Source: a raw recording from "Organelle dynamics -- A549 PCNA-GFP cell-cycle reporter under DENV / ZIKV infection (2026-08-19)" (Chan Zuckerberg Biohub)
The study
Live A549 human lung adenocarcinoma cells, endogenously tagged with PCNA-GFP, were left uninfected (well B2) or given Dengue (B3) or Zika virus (B4) at MOI 5, with 25 fields per condition and 70,000 cells seeded per well. The collection follows cells and their cell-cycle reporter over time under each condition.

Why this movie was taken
It is one field of the Zika well, not selected for what it shows, so it may be uneventful. Left: PCNA-GFP fluorescence (white), a reporter of S-phase DNA replication foci. Right: label-free phase of the same field, one plane. No channel reports which cells are infected. There are 67 frames, 30 min apart, from 5 to 38 h after infection; 0.227 µm per pixel. Virus was added before filming began. Fluorescence is a projection that may not span the full cell depth, reduced in size and shown at gamma 0.55 with fixed contrast; the brightest parts can saturate. Bleaching, drift and focus are uncorrected. Fields of one well can overlap, so they are not independent replicates.

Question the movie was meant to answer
How do the PCNA signal and the appearance, division and survival of the cells behave over this period after exposure to Zika virus, for comparison with uninfected and Dengue wells?

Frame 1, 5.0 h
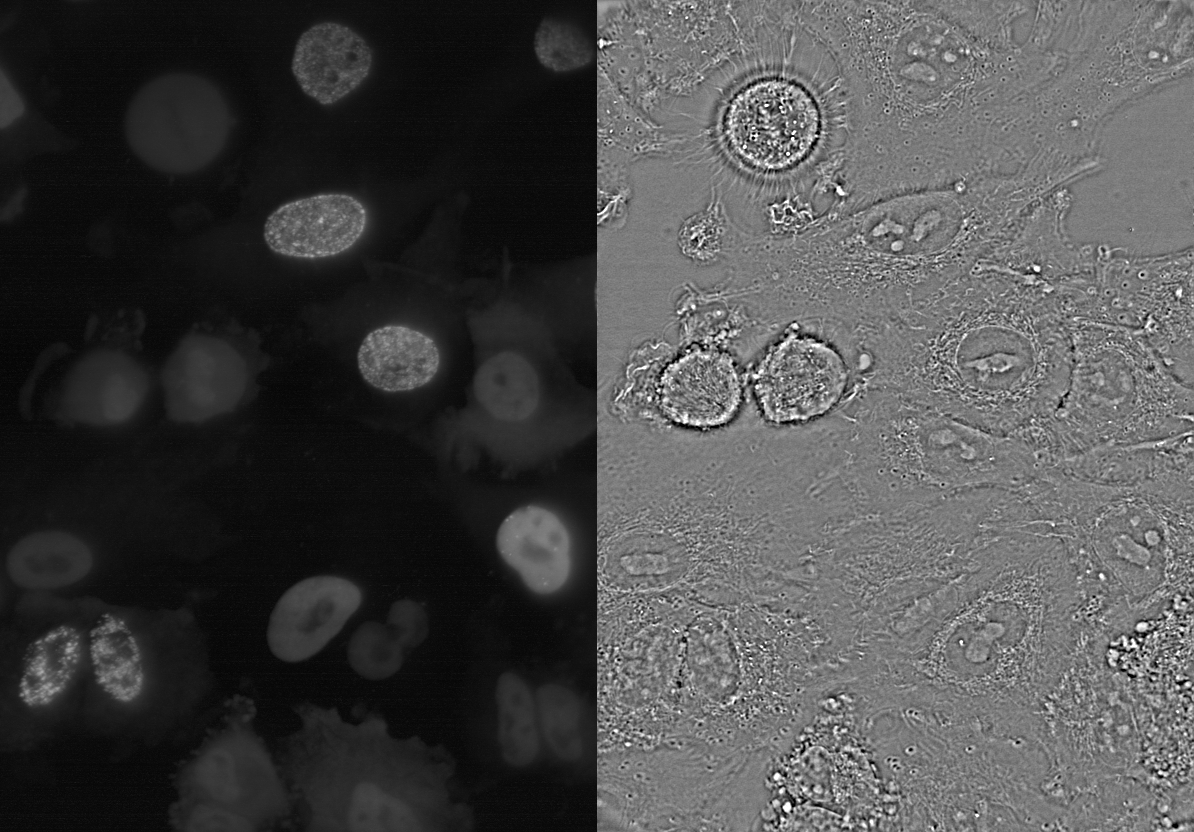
PCNA is the ring-shaped clamp that encircles DNA and holds polymerases at replication forks. Tagged at its own gene, it gathers into foci during S phase and is diffuse in G1 and G2. At mitosis the nuclear envelope breaks down and PCNA spreads through the cell. Zika, an RNA virus, replicates on remodelled ER membranes in the cytoplasm, so any effect on this nuclear cycle would come through host signalling, stress or viral proteins. The movie can show whether cells keep replicating, dividing and surviving, but not which are infected.

At 5 h the population is cycling and unsynchronised. Four nuclei in the upper half carry fine PCNA foci, typical of early to mid S phase. Two adjoining nuclei at lower left, with a boundary visible between them, carry patchier foci around dark nucleoli; they are also replicating, but the stage is uncertain, and early S is possible. Smooth nuclei are in G1 or G2; a brighter one with a few spots is probably entering or leaving S. One cell has rounded up on retraction fibres, its PCNA dispersed except along a darker central band, probably the metaphase chromosomes. Two touching round cells are probably new daughters. Most neighbours are flat with clear nucleoli. A granular lower-edge cell has PCNA throughout its cytoplasm, so it may be respreading after division; stress is the alternative.

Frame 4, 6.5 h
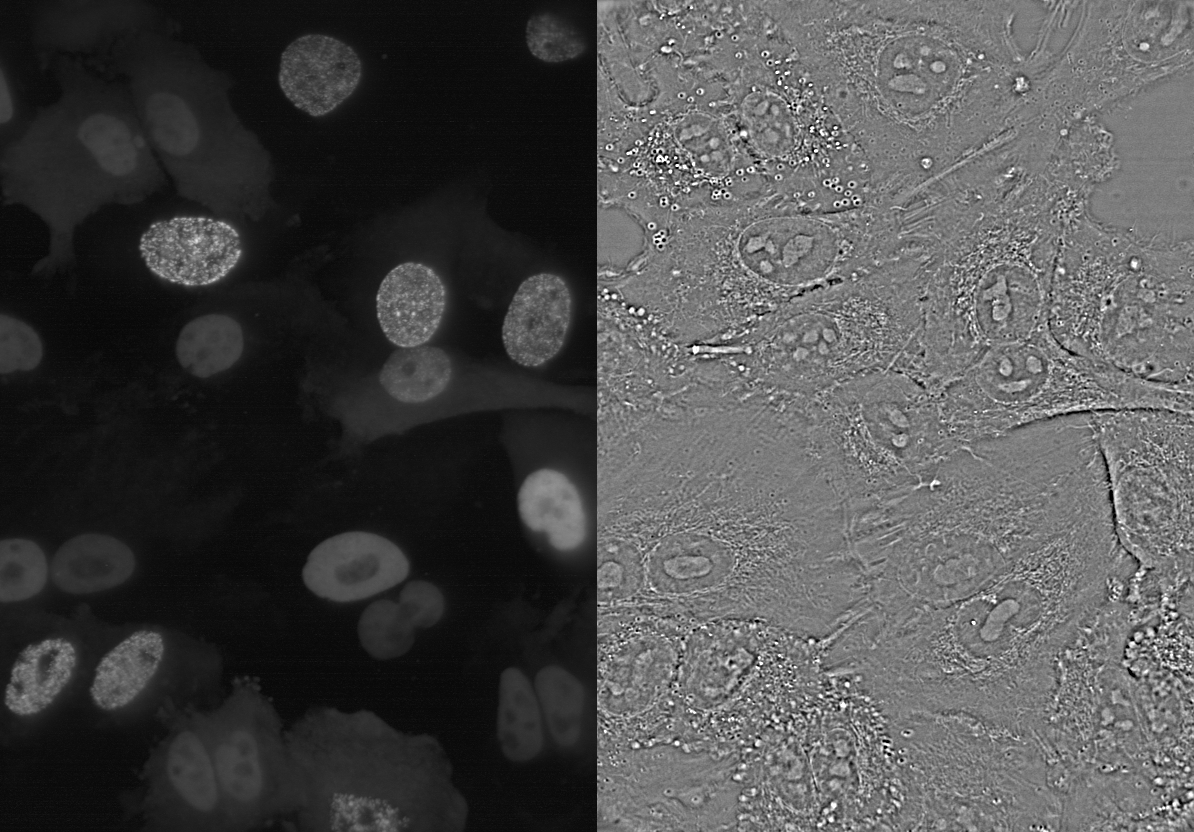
Division and replication both go on without visible obstruction. The rounded cell passed from metaphase to two joined daughters within half an hour, then both flattened onto the substrate and rebuilt their nuclei. PCNA is now concentrated there, with some still in the cytoplasm, as expected while nuclear import recovers in early G1: the nuclei are about 2.5 times brighter than the cytoplasm when first resolved and 3.5 times by 6.5 h. The two touching round cells likewise spread and separated, supporting the reading that they were new daughters.

The bright nucleus with a few spots lost them and became smooth, so it was probably leaving S for G2 as its last replication sites finished. A previously smooth nucleus on the right gained fine foci only by 6.5 h, and another at the lower edge did so by 6 h; both are probably loading PCNA at newly fired origins.

The lower-left pair now shows finer, more even foci, a move from patchy early S toward mid S, not toward late-S clusters. One granular lower-edge cell has flattened around paired smooth nuclei, so it was probably respreading after mitosis. I see no death or clear infection effect.

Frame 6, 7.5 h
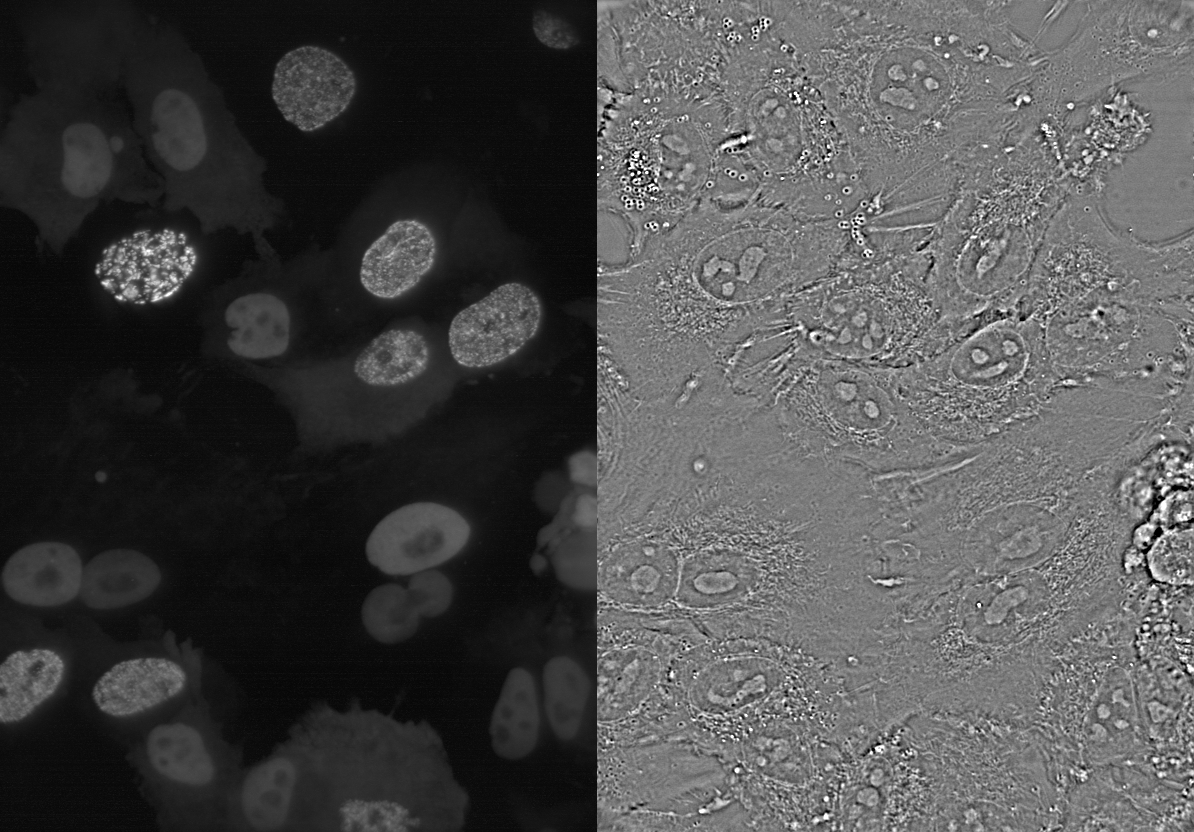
Replication advances in step with the S-phase programme, while one cell at the right edge has left interphase abruptly. In the most intensely focal nucleus, near the upper left, fine PCNA foci merge into fewer, larger clusters, most sharply by 7.5 h. This fits a move from mid toward late S, when clustered heterochromatin replicates. The nucleus that had just gained faint foci now has distinct ones from 7 h on, confirming S-phase entry. The paired nuclei at the lower edge move apart as their cells spread, supporting two early G1 daughters.

The right-edge cell is the one whose bright nucleus lost its last S-phase spots by 6 h. By 7 h it had shrunk and PCNA filled its ragged body, so the nuclear boundary had opened; by 7.5 h it is a cluster of rounded lobes. Envelope breakdown about an hour after S phase ended fits a short G2 and a mitosis with vigorous blebbing. Apoptosis would also disperse PCNA and bleb, so respreading daughters or lasting fragments must decide.

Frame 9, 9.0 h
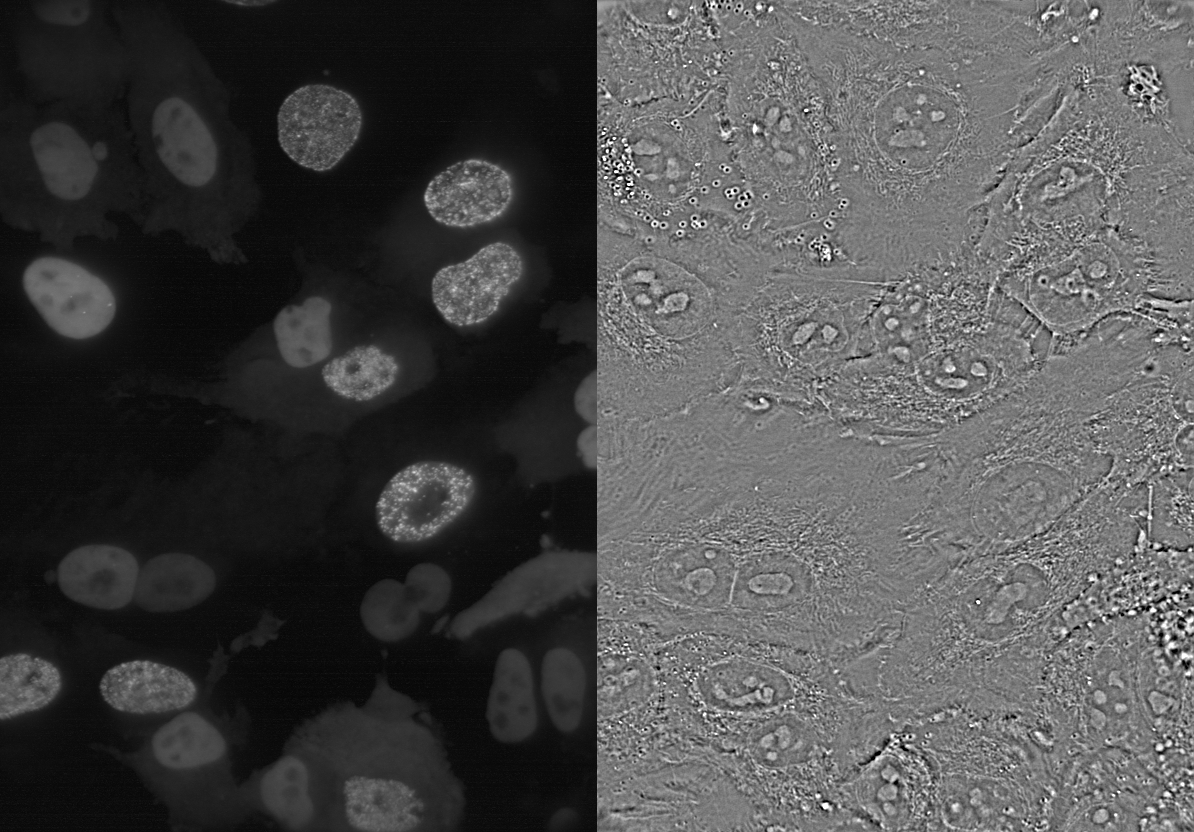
Two nuclei cross opposite ends of S phase. In the late-S nucleus near the upper left, PCNA gathers into fewer, brighter and more separate clusters by 8 h, then is almost entirely diffuse by 8.5 h, with only tiny spots left. The last heterochromatin domains have probably finished copying and released their clamps, putting this cell in G2.

The smooth nucleus with a single large nucleolus, right of centre, goes the other way. It shows faint specks at 8.5 h and is filled with foci by 9 h, sparing the nucleolus, so many origins have probably fired within half an hour. The uppermost nucleus of the right-hand S-phase group brightens along its rim and at internal patches, a shift toward mid S.

At the right edge, the blebbing cell has flattened into spread cytoplasm, with a pair of rounded nuclear lobes and a separate elongated cell by 9 h. That supports mitosis and respreading daughters over apoptosis, though the frame edge hides part of them.

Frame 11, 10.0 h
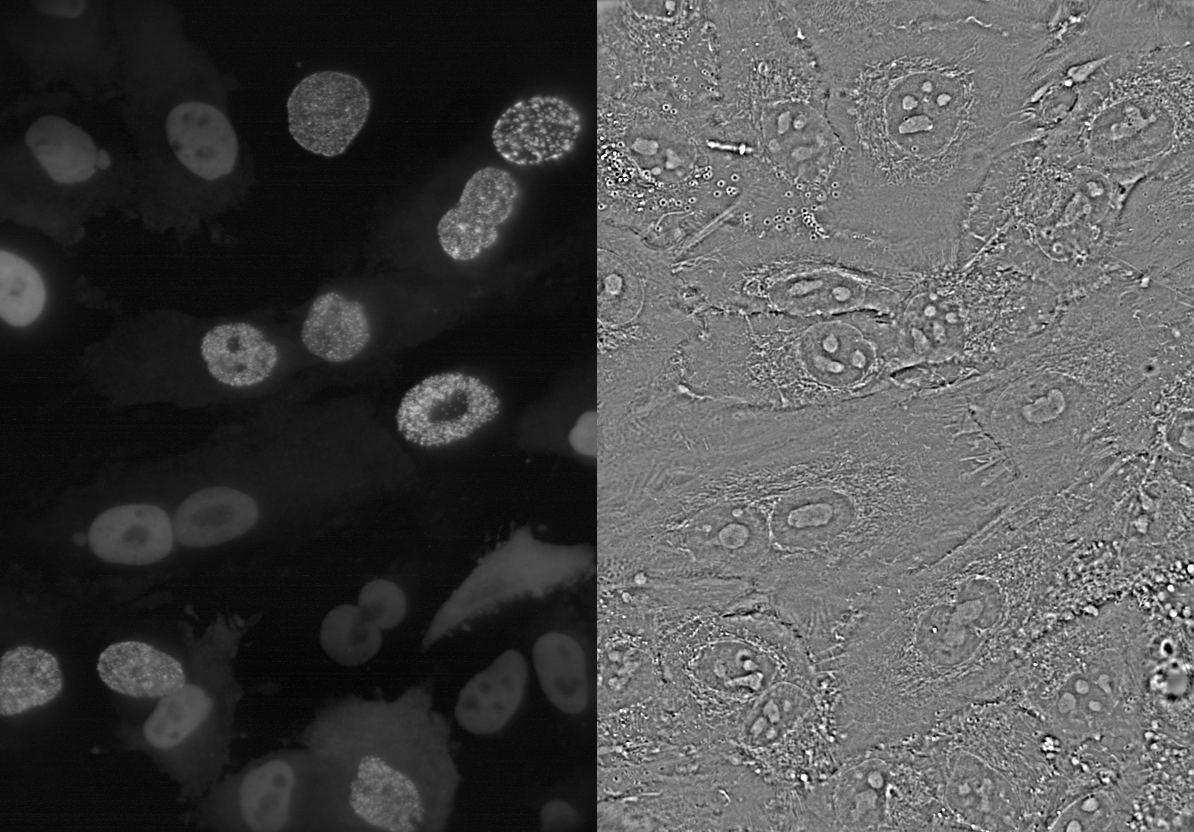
Cells keep moving into and through S phase, with no visible block. Near the centre, the smooth, lobed nucleus beside an S-phase neighbour stays diffuse until 9.5 h, then carries many fine PCNA foci by 10 h, so it has probably just begun firing origins. The two nuclei also slide past each other and separate, whether as overlapping cells or within shared cytoplasm.

The uppermost nucleus of the right-hand group advances at the other end: its foci coarsen, especially along the rim, into bright, well-separated clusters by 10 h. This fits late S, when peripheral heterochromatin replicates. The nucleus below narrows at the waist but keeps its foci, so it is still replicating and not dividing; migration or cytoskeletal squeezing could deform it.

The post-S nucleus on the left stays smooth, supporting G2. The elongated cell at the right edge spreads with diffuse PCNA, but no nucleus is clear within its visible part, so its link to the earlier division remains uncertain.

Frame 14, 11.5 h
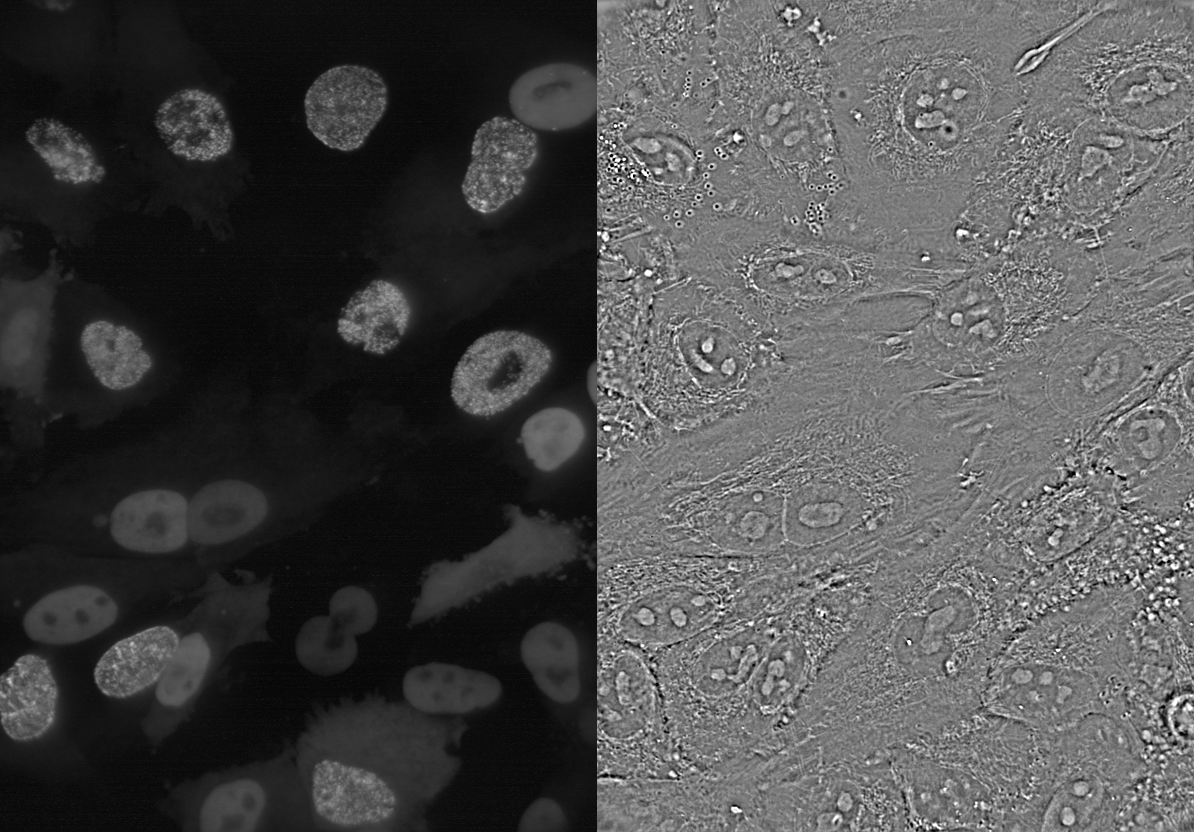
Cells are now crossing three cell-cycle boundaries with no sign of arrest. The uppermost right-hand nucleus finishes S phase: its PCNA clusters are brightest and most separate at 10.5 h, then nearly all gone by 11 h, leaving a smooth nucleus with a few tiny spots. This confirms the late-S reading; the last heterochromatin has probably been copied and its clamps unloaded.

Two neighbouring upper-left nuclei enter S. One is speckled by 11 h; the other shows faint foci then and is filled by 11.5 h. They are the two daughters of the cell that was in metaphase at 5 h, so these sisters passed through G1 in about five and a half hours and fired their origins almost together. The lobed central nucleus, densely focal from 10.5 h, confirms its S-phase entry. It and its former neighbour draw apart, trailing fibres, which favours separate cells.

At the left edge, the nucleus that finished S at 8.5 h gives way at 11 h to a rounded cell with PCNA throughout, then to a flattened one at 11.5 h. This suggests envelope breakdown and mitosis after about two and a half hours of G2, but chromosomes and paired daughters are not visible.

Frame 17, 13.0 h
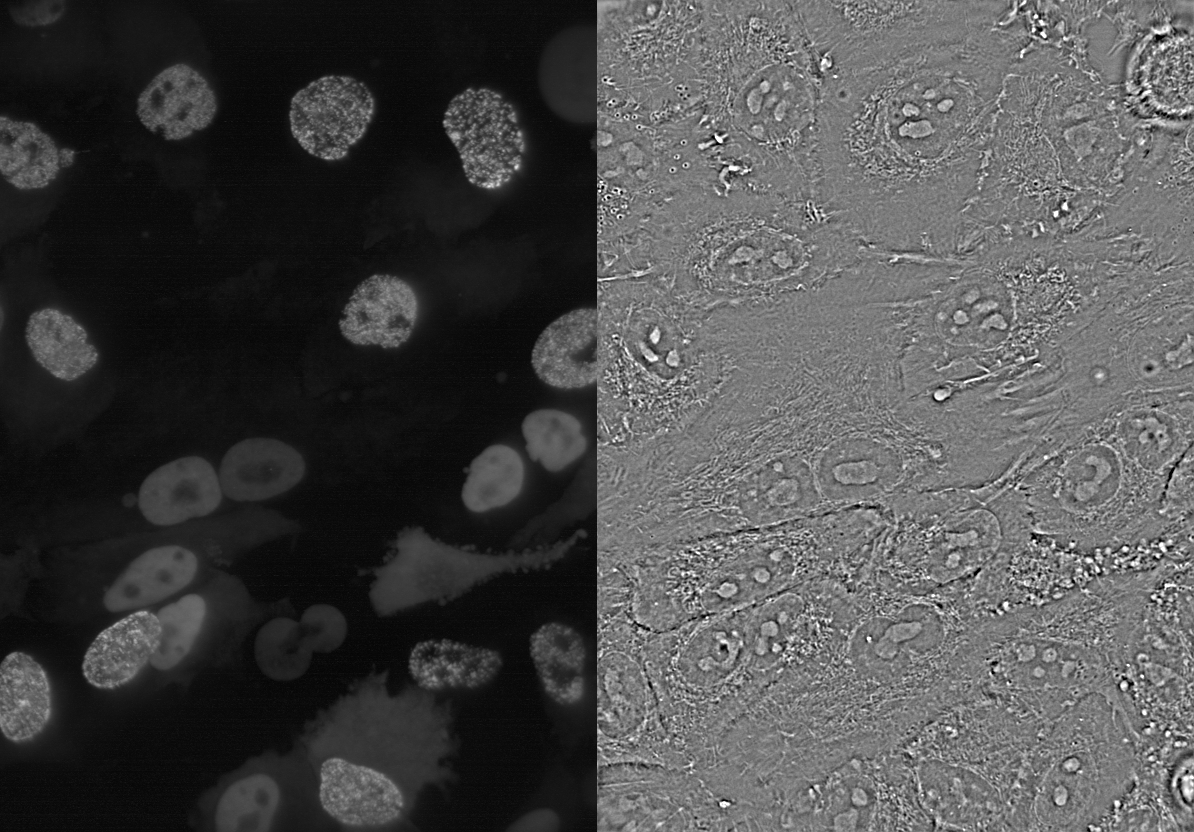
Cells continue to start, finish and leave replication about 13 h after virus was added, so no general block is visible. Two neighbouring lower-right nuclei enter S phase: one is smooth until 12 h and speckled with PCNA by 12.5 h, the other fills with foci only at 13 h. Their origins probably fired within half an hour of each other, as sister cells might do. The waisted nucleus near the upper right moves the other way, its foci separating into bright clusters along the rim and interior, a late-S pattern.

The nucleus above it, which finished S phase around 11 h, stays smooth through 12.5 h. By 13 h its cell has rounded up and PCNA fills a dim disc, so it has probably entered mitosis after roughly two hours of G2, although chromosomes are unresolved.

The elongated cell keeps diffuse PCNA without rebuilding a bright nucleus, unlike the earlier daughters, which weakens its link to the right-edge division. No cell visibly dies.

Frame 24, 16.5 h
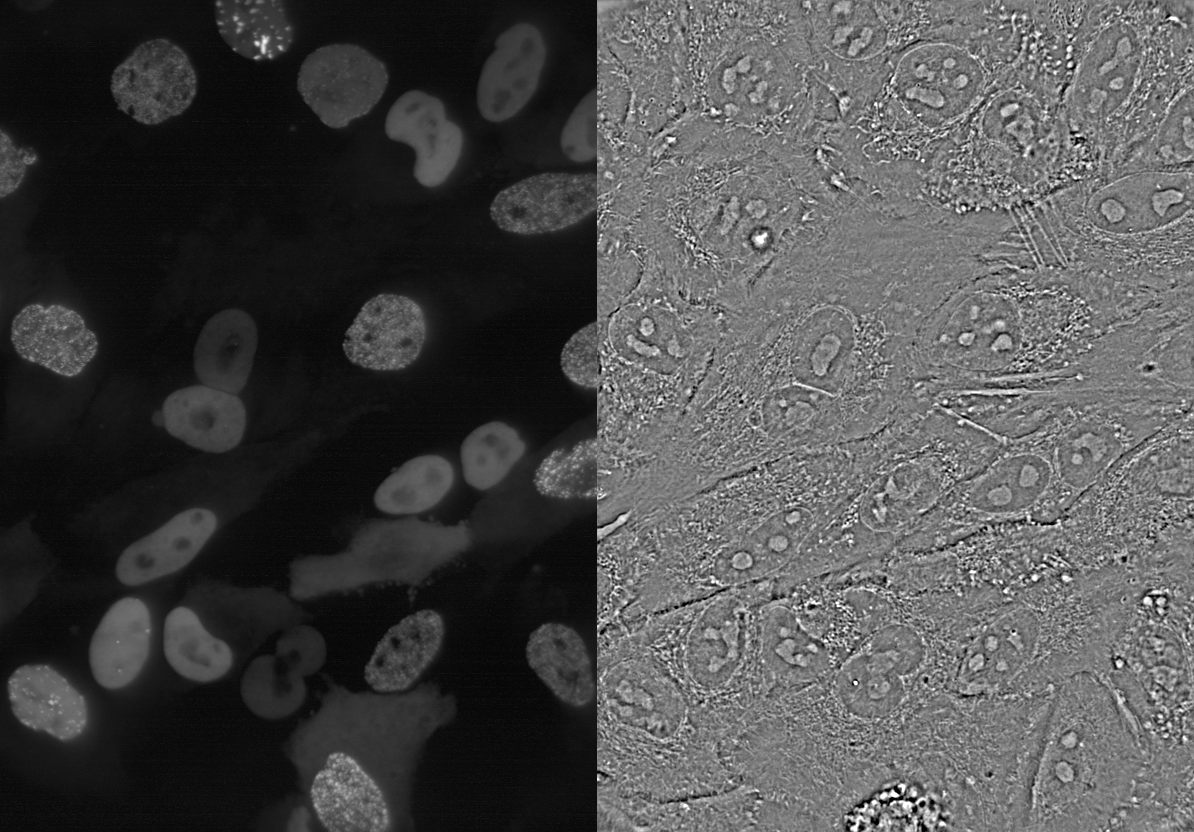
Several cells finish copying their DNA over this interval, so replication is still running to completion 16.5 h after virus was added. The waisted upper-right nucleus gathers PCNA into ever fewer, brighter clusters through 15 h and is smooth by 15.5 h, confirming late S and placing it in G2. Its neighbour toward the center of the upper row loses its foci between 14 and 15 h. Two lower-left nuclei finish about half an hour apart: clusters in both are bright at 15.5 h, one is nearly clear by 16 h and the other mostly diffuse by 16.5 h. The last heterochromatin has probably been copied and its clamps unloaded.

The rounded upper-right cell turns lobed and granular at 13.5 h. Flattened cells with smooth nuclei occupy that corner later, probably its daughters, though separation is not clearly seen. A granular cell rounds up at the lower edge by 16.5 h; mitosis or death remains open. The elongated cell retracts its tail and still shows no PCNA-rich nucleus, so it may be abnormal.

